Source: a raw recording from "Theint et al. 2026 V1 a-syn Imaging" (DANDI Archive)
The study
Lewy body dementias involve alpha-synuclein aggregates in cortical neurons and impaired visual perception. Thy1-jRGECO1a mice were injected in primary visual cortex (V1) with alpha-synuclein pre-formed fibrils, which seed aggregates, or a control solution, then imaged awake through a cranial window over the following months.

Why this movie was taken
It is one of many recordings of spontaneous or visually evoked activity, not chosen for its content. Mouse 408, awake and head-fixed, faces a black screen 5 months after injection; which injection is not stated. The plane is 15 µm deep. The red calcium indicator jRGECO1a brightens in neurons and their processes when they fire; it does not report aggregates. Left: fluorescence. Right: dF/F of the same field against each pixel's 30th percentile, 0% black to +60% white, smoothed; faint flickering grain is photon noise. Pixels are 1.1 µm. The clip runs 0 to 59.6 s in 150 frames, each averaging four raw frames taken at 10 Hz (0.4 s per frame), an excerpt of a longer recording. Frames were rigidly aligned; motion in depth and bleaching are uncorrected. Brief events are blurred by averaging. No stimulus events are listed.

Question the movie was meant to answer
What spontaneous calcium activity, if any, occurs in this field, where and when?

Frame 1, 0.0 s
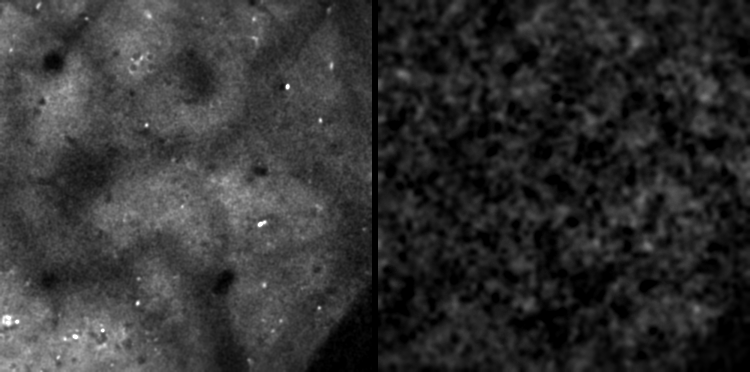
At 15 µm depth this plane probably lies in the outermost layer 1 of visual cortex, a felt of pyramidal-cell apical tufts and incoming axons with very few neuronal cell bodies. That fits the frame: jRGECO1a forms a diffuse neuropil haze, and only a few structures look like somata, the clearest a faint ring with a tapering process near the top. The darker bands and round dark spots are probably blood vessels, or shadows of pial vessels above, which hold no indicator. The dark corner may be a larger vessel or tissue outside the brain surface. The small bright puncta could be neurite cross-sections, autofluorescent pigment or indicator trapped in lysosomes, which responds poorly to calcium in other jRGECO1a work (PMC4846379, PMC6181368); they cannot be read as alpha-synuclein aggregates.

When neurons fire, calcium enters through voltage-gated channels, and in tufts also through NMDA receptors, and jRGECO1a brightens. One branch would give a small local streak; many axons and tufts driven together, for example by arousal or locomotion, would lift the haze broadly. With a black screen, the recording probes this internally generated activity.

At present dF/F is low but not zero, so the neuropil sits modestly above the clip's baseline, with no distinct dendrite or patch lit. The slightly higher signal toward the right of the field is too weak to call activity.

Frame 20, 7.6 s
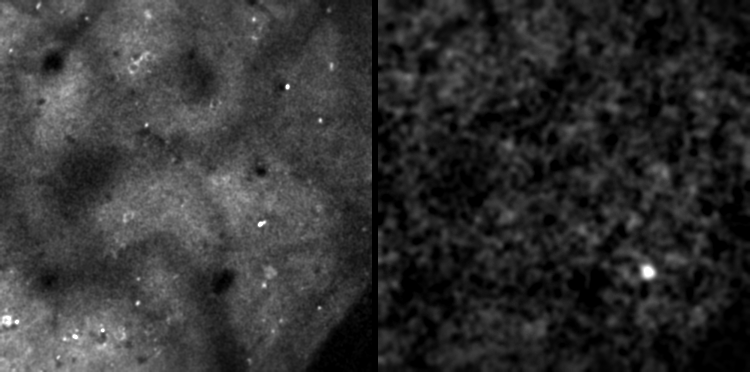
The neuropil's shared calcium level sags twice and then surges, and several cell-like sites fire around the surge. Haze is low from about 2.0 to 3.6 s, recovers by 4.8 s, drops again at 5.2 to 5.6 s, and peaks at 6.8 s above its starting level. The brightest constant puncta do not follow these swings, so many tufts and axons losing and regaining common drive fits better than movement in depth.

A short arc beside a dark, probably vascular, band lights at 6.4 s, peaks at 6.8 s and is gone by 7.6 s. At 6.8 s the ringed structure near the top also brightens with a thin branch, and a second ring lights right beside it. Both have bright rims around dark centres, as somata whose nuclei exclude the indicator would.

A compact site in the felt toward the dark corner then builds over about 0.8 s to its peak at 7.6 s, when it is the field's strongest signal. In the fluorescence it matches a rounded patch roughly 15 µm across. This stepwise climb, while the haze is falling from its peak, fits a calcium transient in one cell body or thick dendrite better than a structure moving into focus.

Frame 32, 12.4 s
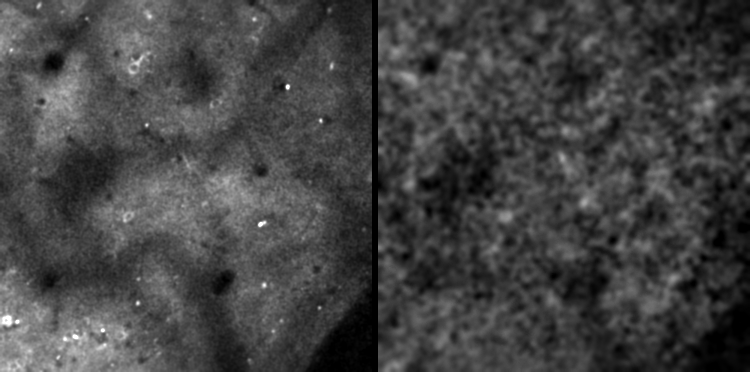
Two cell-like structures fire at about the same time, within a broad rise in neuropil calcium. The earlier compact spot has largely faded at 8.0 s and is gone by 8.4 s, as a brief transient would. The haze flickers between low and high until 8.8 s, then stays low from 9.2 to 10.8 s. In that trough one small spot near the upper edge holds its signal from 9.6 to 10.4 s, probably a neurite or cell firing on its own.

The haze jumps at 11.2 s, when the structure near the top begins to brighten. At 11.6 s it and a ringed structure in the central felt peak together, the upper one with a tapering process and a thin branch. A bright rim around a dark centre fits indicator kept out of a nucleus, so both are probably sparse layer 1 somata. A patch in the felt near a small dark, probably vascular, spot brightens more weakly, and a neighbouring site follows at 12.0 s.

By 12.4 s the cells have mostly faded while the haze reaches its highest level so far, with a thin neurite visible. This sequence suggests a shared input, perhaps arousal, recruiting cells and many axons and tufts; the constant puncta do not brighten with the haze, so refocusing is a weaker explanation.

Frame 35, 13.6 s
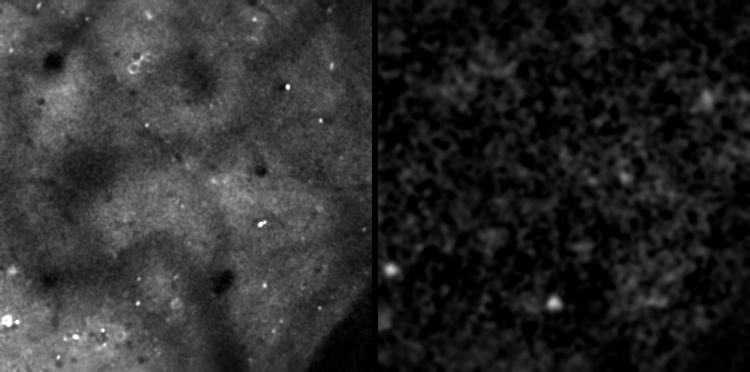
The broad neuropil signal collapses while a few cell-sized sites stay bright, so local firing now separates from the shared haze. At 12.8 s the haze is still high and two compact sites flash, one in the central felt and one among the bright puncta; the second has faded by 13.2 s and the first is much weaker. A third site, at the edge of the field beside that cluster, is clear at 13.2 s and holds through 13.6 s. A fourth, near the dark, probably vascular, spot at the lower end of the felt, starts weakly at 13.2 s and stands out at 13.6 s, where a faint ring suggests a soma. These staggered onsets fit separate cells or thick dendrites firing rather than one synchronous burst.

The haze drops by more than half within 0.4 s. Somata in Thy1-jRGECO1a mice lose half their signal in about 0.11 to 0.18 s (PMC6181368), so a fall this fast is within the indicator's reach if many axons and tufts stop together. The brightest puncta do not dim with it, as they would if the plane had moved, so a field-wide pause in firing is the better reading.

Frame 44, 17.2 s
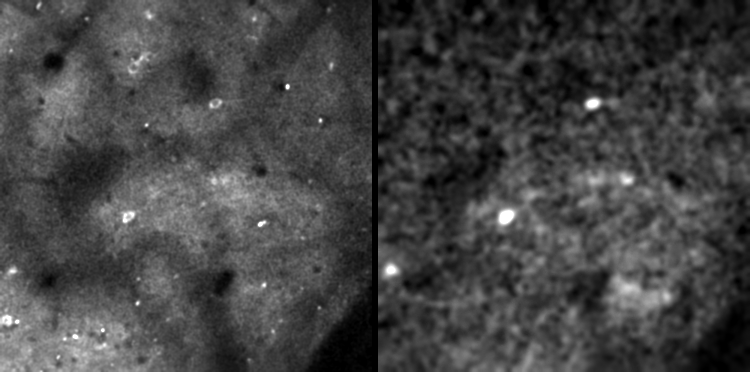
At least two cells, probably layer 1 neurons, show strong calcium signals by 17.2 s, while the field's haze repeatedly drops and returns. Both have a bright rim around a dark centre. They fire more weakly at 15.2 to 15.6 s; the one in the central felt builds again to 16.4 s, dips at 16.8 s and roughly doubles that level at 17.2 s, while the one farther up stays quiet from 16.0 to 16.8 s and then jumps within 0.4 s.

Other sites keep their own timing. A spot in the central felt stays lit from 15.2 s and peaks at 16.0 to 16.4 s. Its neighbour beside the small vessel-like spot is lit over the same stretch but peaks earlier, at 15.6 s, and returns at 17.2 s. The ringed structure near the top is raised from 16.0 to 16.8 s, and the edge site at 15.6, 16.0 and 17.2 s. One site beside the bright puncta lights only in the trough at 14.4 s. These different sequences fit separate cells or dendrites firing.

The haze is nearly absent from 14.0 to 14.8 s and at 16.8 s but raised from 15.2 to 16.0 s and at 17.2 s. The brightest constant puncta do not share this switching, so it most likely reflects axons and tufts firing and pausing together. A diffuse patch roughly 50 µm across near the dark corner exceeds the haze at 17.2 s, probably locally active tufts or axons.

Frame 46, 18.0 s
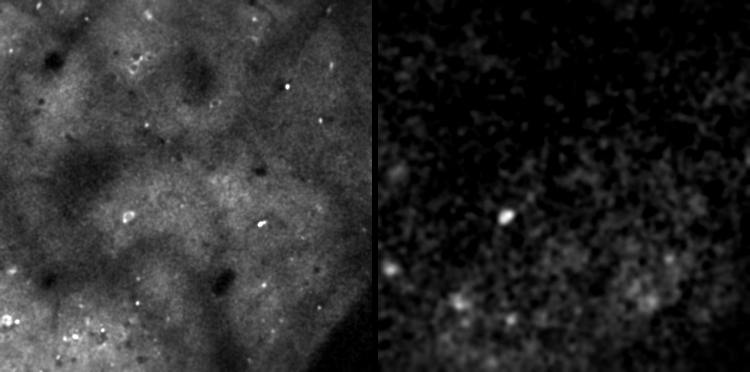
The two ringed cells now part ways: the one in the central felt keeps a strong calcium signal through 18.0 s, while the one farther up is about half as bright at 17.6 s and near baseline by 18.0 s. The central cell stays lit as the surrounding haze collapses, so its signal is not just a share of the field-wide rise. Continued firing, or calcium and indicator still clearing after a stronger burst, would fit. The upper cell's faster loss suggests a briefer burst.

The neuropil quiets unevenly, more in the upper half of the field than around the central cell and below it. Its patches can therefore differ in drive over a few hundred micrometres.

The edge site fades more gradually and is still visible at 18.0 s, while the site beside the small vessel-like spot is nearly lost by 17.6 s. The patch near the dark corner weakens but stands well above the fallen haze, which supports locally active tufts or axons. Two small sites near the bright puncta appear only at 18.0 s, probably brief local firing.

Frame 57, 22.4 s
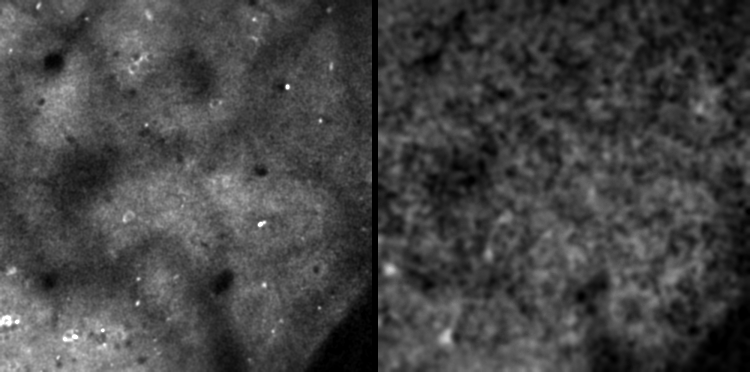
The neuropil falls silent and then returns in three successively stronger surges, and single cells fire in both the trough and the climb. The central ringed cell fades step by step from 18.0 to 18.8 s, as calcium clearing after a burst would. A site beside the bright puncta then appears at 19.6 s and is the strongest at 20.0 s; its forked outline suggests a soma edge or branching dendrite. Because the haze is so low, local firing is its likeliest cause.

From 20.4 s the felt brightens unevenly, peaking near 20.8, 21.6 and 22.4 s with dips between, the last peak the highest. The brightest constant puncta do not follow, so repeated shared drive to axons and tufts is the likeliest cause. Between the last two surges, at 22.0 s, the central cell fires again and is the strongest signal in the field, then is gone by 22.4 s.

The edge site is lit from 20.8 s onward. A site among the puncta lights from 21.2 s with a short process, probably a dendrite, and a patch of upper right neuropil brightens at 21.6 s and outlasts the dip that follows.

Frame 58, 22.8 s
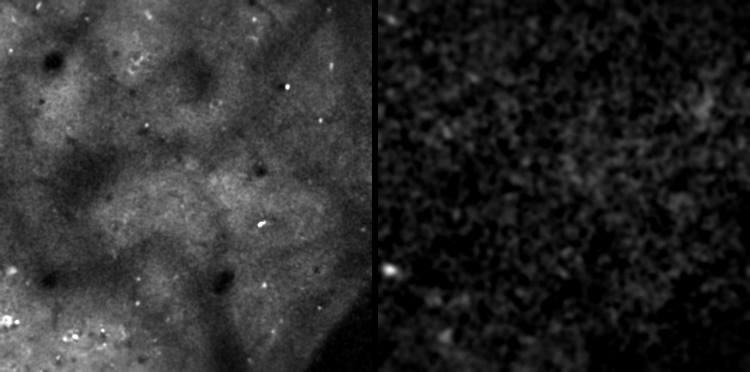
The cell-sized site at the field's edge, beside the bright puncta, brightens further while the neuropil around it drops steeply within 0.4 s. At 22.8 s it is the strongest signal in the field, about 50% above its baseline. It often rises with the haze, but here it outlasts it, so local firing, or calcium still clearing from a soma or thick dendrite, is its likeliest cause.

The fall in the haze is within the speed of jRGECO1a in these mice, and the brightest constant puncta do not dim with it. A shared pause across axons and tufts therefore explains it better than movement of the plane. The spot among the puncta keeps a weak signal although its short process is no longer distinct. A faint diffuse patch in the upper right neuropil persists, perhaps locally active tufts or axons.

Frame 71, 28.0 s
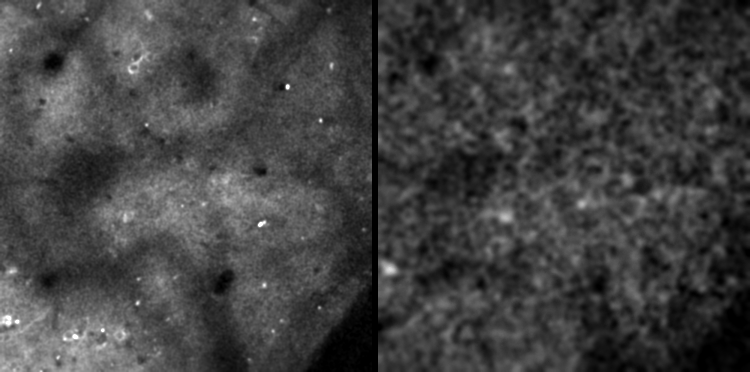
At least five cell-like sites fire in turn while the neuropil is mostly quiet, the clearest evidence so far for independent spontaneous firing. A site past the end of the bright puncta flashes at 23.2 s, the central ringed cell is lit at 23.6 s with a short process, and a forked site beside the puncta follows at 24.0 s. A small ring among the puncta builds from 24.4 s to a peak near 24.8 s. The ringed structure near the top then peaks at 25.6 s and fires again at 26.8 s. Soma and process brightening together suggests spikes carrying calcium into a dendrite. The upper ring's shape is the same between its two peaks, so it is a cell changing in calcium and not a structure losing focus. Their identity is uncertain: Thy1-jRGECO1a lines label mainly glutamatergic pyramidal neurons (PMC6181368), whereas layer 1 somata are mostly inhibitory.

The haze is nearly absent at 23.6 to 24.8 s, then climbs from 26.4 s to a high level at 28.0 s. The edge site, gone by 23.6 s, returns with it at 26.8 s, and the arc seen earlier beside the dark band lights briefly at 27.6 s. The constant puncta do not follow the haze, which favours shared drive to axons, tufts and some cells.

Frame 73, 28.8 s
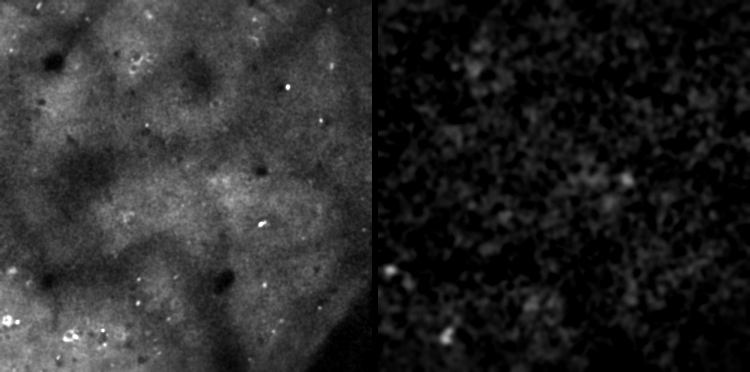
A cell among the bright puncta fires as the neuropil signal peaks and then collapses. At 28.0 s that site does not stand out in dF/F. By 28.4 s it is the strongest signal in the field, and it is weaker but still clear at 28.8 s. Its crescent shape, with a ring-like outline in the fluorescence, fits a soma with an unlabelled nucleus. A fast rise and slower decline suit a short burst of spikes. A faint streak runs from it at 28.4 s, perhaps a dendrite, but is too brief to be sure.

The edge site and the one beside the small vessel-like spot also outlast the haze, so neither simply tracks it. The central cell's weak signal, by contrast, fades.

The haze reaches its highest level so far at 28.4 s and drops within 0.4 s. The structure near the top keeps its ring and process through that step and only dims slightly, and the constant puncta hold their brightness. The plane has therefore probably not moved much, and a field-wide pause in firing across axons and tufts is the likelier cause.

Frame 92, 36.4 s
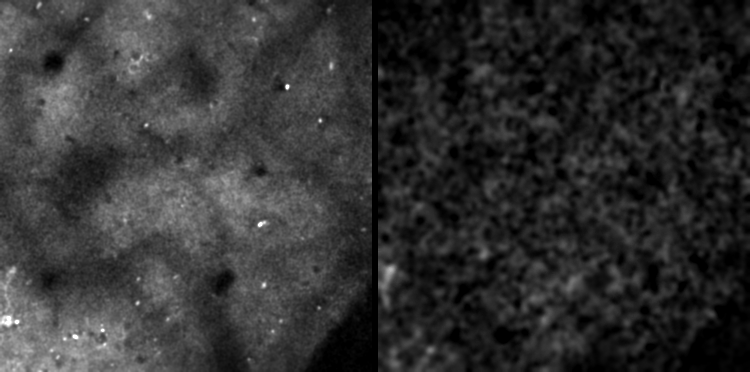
Sparse cells fire in turn, first against quiet neuropil and then between rapid field-wide surges. A site beside the lower vessel-like spot flashes at 29.6 s, the central ringed cell is lit at 30.0 s, and the small ring among the bright puncta at 30.4 s. The crescent-shaped cell, almost lost at 30.0 s, is strong again at 31.2 s, so a second short burst is likely. The edge site brightens at 32.4 s, and the ringed cell above the central felt fires strongly and alone at 35.6 s.

From 31.6 to 34.8 s the haze switches between clearly raised and nearly absent, raised at 31.6, 32.4, 33.2 and 34.4 to 34.8 s and low between. Brightest puncta that do not follow these swings argue against refocusing, so axons and tufts seem to surge together every second or so; averaging may hide faster beats.

By 36.4 s the haze again covers most of the field. Beside it an elongated signal appears at the field's edge, matching a thin, winding neurite in the fluorescence, which fits calcium filling a stretch of dendrite or axon, although one brief view cannot exclude refocusing.

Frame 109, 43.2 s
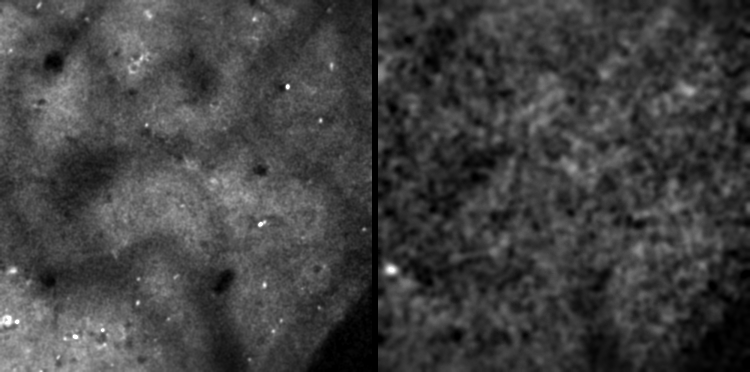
The layer 1 neuropil is mostly quiet for about four seconds, then its calcium signal climbs to one of its higher levels so far. dF/F is almost absent at 37.6, 38.0 and 40.0 to 40.4 s, with modest returns at 37.2 s and from 38.4 to 39.6 s. In that quiet, the second ring beside the structure near the top brightens from 38.8 to 39.2 s, a local transient in the cell that lit at 6.8 s. A site past the end of the bright puncta, lit before at 23.2 s, also fires at 38.4 s.

From 40.8 to 43.2 s the haze rises across the field. The constant puncta do not brighten with it, so a gradual rise through the labelled felt fits axons and tufts sharing drive, perhaps with arousal. A thin neurite near the lower left vessel-like spot and fine streaks appear as it peaks, possibly active processes.

The edge site lights at 42.0 s, is the field's strongest signal from 42.4 s, and holds to 43.2 s. It reaches its plateau before the haze peaks, so local firing in a cell that also shares the field's drive is likely.

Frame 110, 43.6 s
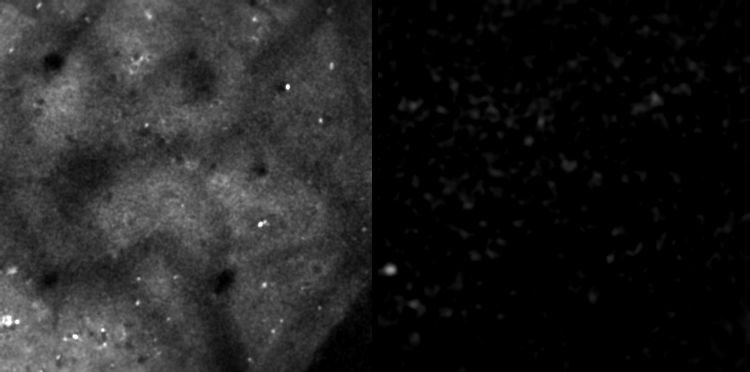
The neuropil signal collapses almost completely within 0.4 s, in every part of the field. A fall this fast is possible for jRGECO1a in these mice, whose somata halve their signal in under 0.2 s (PMC6181368), if axons and tufts stop firing together. The brightest puncta, probably trapped indicator that ignores calcium, keep their brightness through the step, and the ring near the top keeps its shape. A movement in depth large enough to remove the haze should have changed both, so the preceding rise is better read as shared drive that ends abruptly.

The edge site falls only modestly and remains the field's strongest signal, consistent with calcium still clearing from a soma or thick dendrite after local firing. A faint patch in the upper right neuropil does not quite match the brightest spot there at 43.2 s, so I would not call it persistent activity. The upper ring stays visible without a clear dF/F signal.

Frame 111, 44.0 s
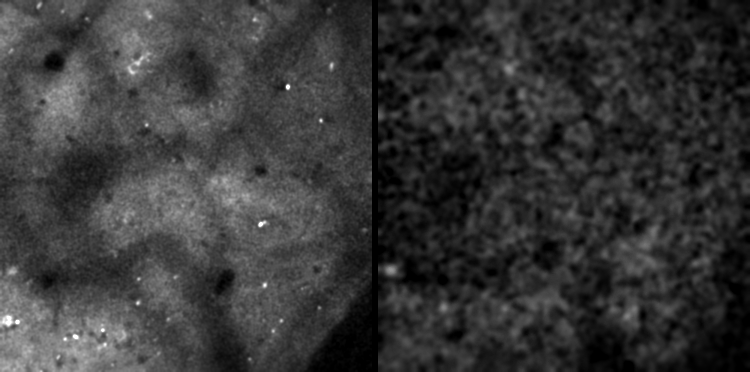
The neuropil signal returns across the field within 0.4 s, to a modest level and about equally in each quarter. jRGECO1a can rise this fast if many axons and tufts fire together, and in other V1 recordings neuropil fluctuations stay coherent over at least 200 µm (PMC5519560). The brightest puncta do not rise with it and the ring near the top keeps its outline, so renewed shared drive is the likeliest cause. The weak dF/F at that ring is at most a small calcium rise in the cell.

The edge site keeps dimming as the haze rises, separating the two. Its decline since 43.2 s, to a little over half, fits calcium clearing after local firing, which supports some independence. Felt near the dark corner brightens slightly more than its surroundings, too weakly so far to call local activity.

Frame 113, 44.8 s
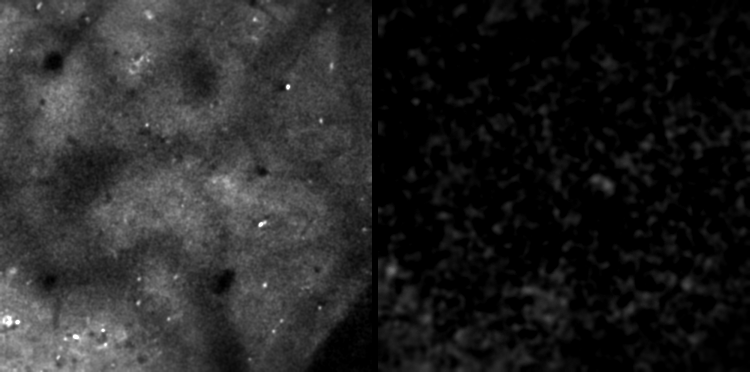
The neuropil signal holds at its modest level through 44.4 s, then nearly vanishes by 44.8 s, another abrupt end to activity shared by many axons and tufts. The structure near the top stays a ring with a process through this step and only dims, so a change of focus is unlikely. Felt beside the dark corner stands out more clearly at 44.4 s but is lost with the haze, which gives little support for local activity there.

The edge site pauses in its decline at 44.4 s, about as bright as at 44.0 s, and then dims further. Another brief burst, or a share of the field-wide signal added to its decay, would fit.

A faint crescent in the central felt emerges as the haze falls, where a patch also brightened weakly at 11.6 s. It could be a soma or dendrite beginning to fire, but it is separate from the central ringed cell and one weak frame is not enough to be sure.

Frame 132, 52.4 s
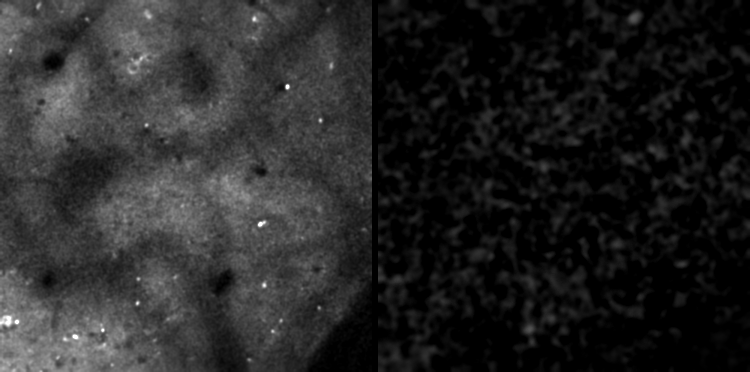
At least four cell-like sites are active together around 48.8 s, between stretches of near-silence in layer 1. The central ringed cell brightens in place, its rim distinct around a dark centre. The spot in the central felt that peaked at 16.4 s lights from 48.4 to 49.2 s with a thin process trailing from it, as calcium filling a soma and dendrite would look. A compact spot between the puncta and the lower vessel-like spot is also bright, and the edge site returns. The near-coincidence could reflect shared input, but it is seen only once, and all four are gone by 50.0 s. Just before, at 48.0 s, the small ring among the bright puncta fires strongly and alone while the haze is nearly absent.

The structure near the top keeps its ring shape throughout, at 48.8 and 50.0 s alike, so the plane is steady and these are calcium changes. The haze stays low from 44.8 to 46.8 s and then returns only in brief, modest surges, so shared drive is weaker than earlier.

The forked site beside the puncta lights weakly at 45.2 s. A faint spot at 52.0 to 52.4 s lies where a site fired at 23.2 and 38.4 s, so a small repeat transient is likely.

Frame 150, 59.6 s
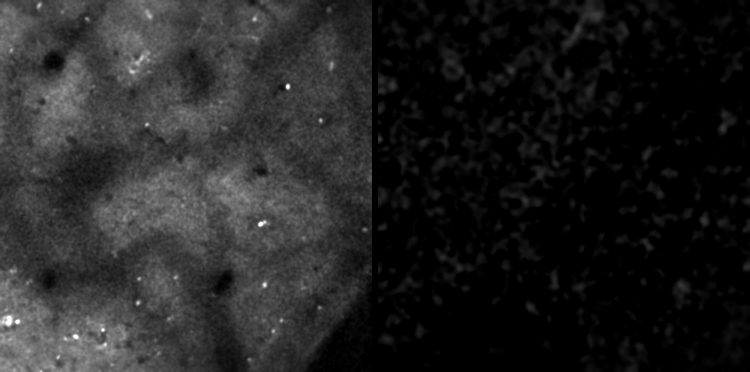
Layer 1 returns to near-silence, with only a few local signals as the recording ends. At 53.6 s the neuropil rises modestly across the field and two small sites stand out in the upper felt. The sharper one is a new punctum beside a constant one and lasts one frame, so it is too brief to assign. The other is the site that arced beside the dark band at 6.4 s; it peaks at 54.0 s, when the ringed cell above the central felt also brightens weakly. These are gone or fading by 54.8 s.

The forked site beside the bright puncta then rises from 55.6 s, peaks at 56.8 s and fades by 57.6 s while the neuropil around it falls dark. It overlies a bright punctum, but a graded rise and fall over about two seconds fits a calcium transient better than displacement. The haze favours the upper left felt at 56.0 s, so patches of neuropil may differ in drive.

From 56.4 s the haze stays near its floor to the end. The ringed structure near the top brightens weakly at 58.8 s and a spot at the field's edge at 58.4 to 58.8 s; by 59.6 s both have faded, leaving a faint streak near the top edge, perhaps a dendrite, too brief to call active.

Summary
The felt of layer 1 in visual cortex is made of apical tufts and axons, with few cell bodies. jRGECO1a reports calcium entering them during firing. Two kinds of activity appear. Probable somata and neurites lit briefly and sparsely, mostly at different times: two adjacent rings and a short arc at 6.8 s, a compact site at 7.6 s, two ringed cells at 11.6 s, and staggered sites from 12.8 to 13.6 s. At 17.2 s two ringed cells were strongly lit, and the central one outlasted the haze at 18.0 s. At least five sites fired in turn from 23.2 to 26.8 s, a crescent-shaped cell at 28.4 and 31.2 s, a lone ringed cell at 35.6 s, and several sites together at 48.8 s. The neuropil haze also rose and fell across the whole field, up to about 20% above its quietest level and often within 0.4 s. The brightest constant puncta did not follow it and fine anatomy kept its shape, so shared firing of axons and tufts is the best reading. These surges weakened late, and the haze stayed near its floor from 56.4 s.

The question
The movie largely answers this. Spontaneous activity occurs as sparse, brief events in cell-like structures and perhaps neurites: in the central felt, farther up the field, near the top, among the bright puncta, at the field's edge and near small vessel-like spots. The best evidence is at 17.2 to 18.0 s, when the central cell stays lit as the haze collapses, and at 23.2 to 26.8 s, when structures light in turn in mostly quiet neuropil. Field-wide neuropil activity is also likely. Its falls are not too fast for this indicator in Thy1 mice, where somata halve their signal in under 0.2 s (PMC6181368), and V1 neuropil is coherent over at least 200 µm in other recordings (PMC5519560). Small depth movements and averaging still prevent reliable event counts, and nothing here shows any effect of alpha-synuclein.

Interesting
First, ringed cells that are faint or hardly visible at rest (0.0 s) shine at 11.6 and 17.2 s. They could be layer 1 neurons with low resting calcium, unexpected in a Thy1 line. The one near the top has a tapering process and branch, so I am fairly confident that it is a soma. A volume stack, then staining the same cells for GABA and NDNF, would test their type.

Second, cells differ in how they relate to the haze. The edge site tends to rise with it (correlation of fast changes about 0.57), while the small ring and the forked site among the puncta tend to fire in its troughs (about -0.3), as at 24.8, 48.0 and 56.8 s. In other V1 work pyramidal cells range from strongly to weakly network-coupled (PMC6557841); cells held down during shared drive are a further possibility. Confidence is low to moderate, with one minute and sites chosen afterwards. Longer recordings compared with time-shifted traces would test it, ideally with pupil and running records.

Third, felt near the dark corner brightens as a patch roughly 50 µm across at 17.2 s and stays above the haze at 18.0 s. Locally clustered tufts or axons could be active together. Confidence is moderate, because it is seen clearly once. Fast multi-plane imaging with a calcium-insensitive label would separate activity from any tilt.

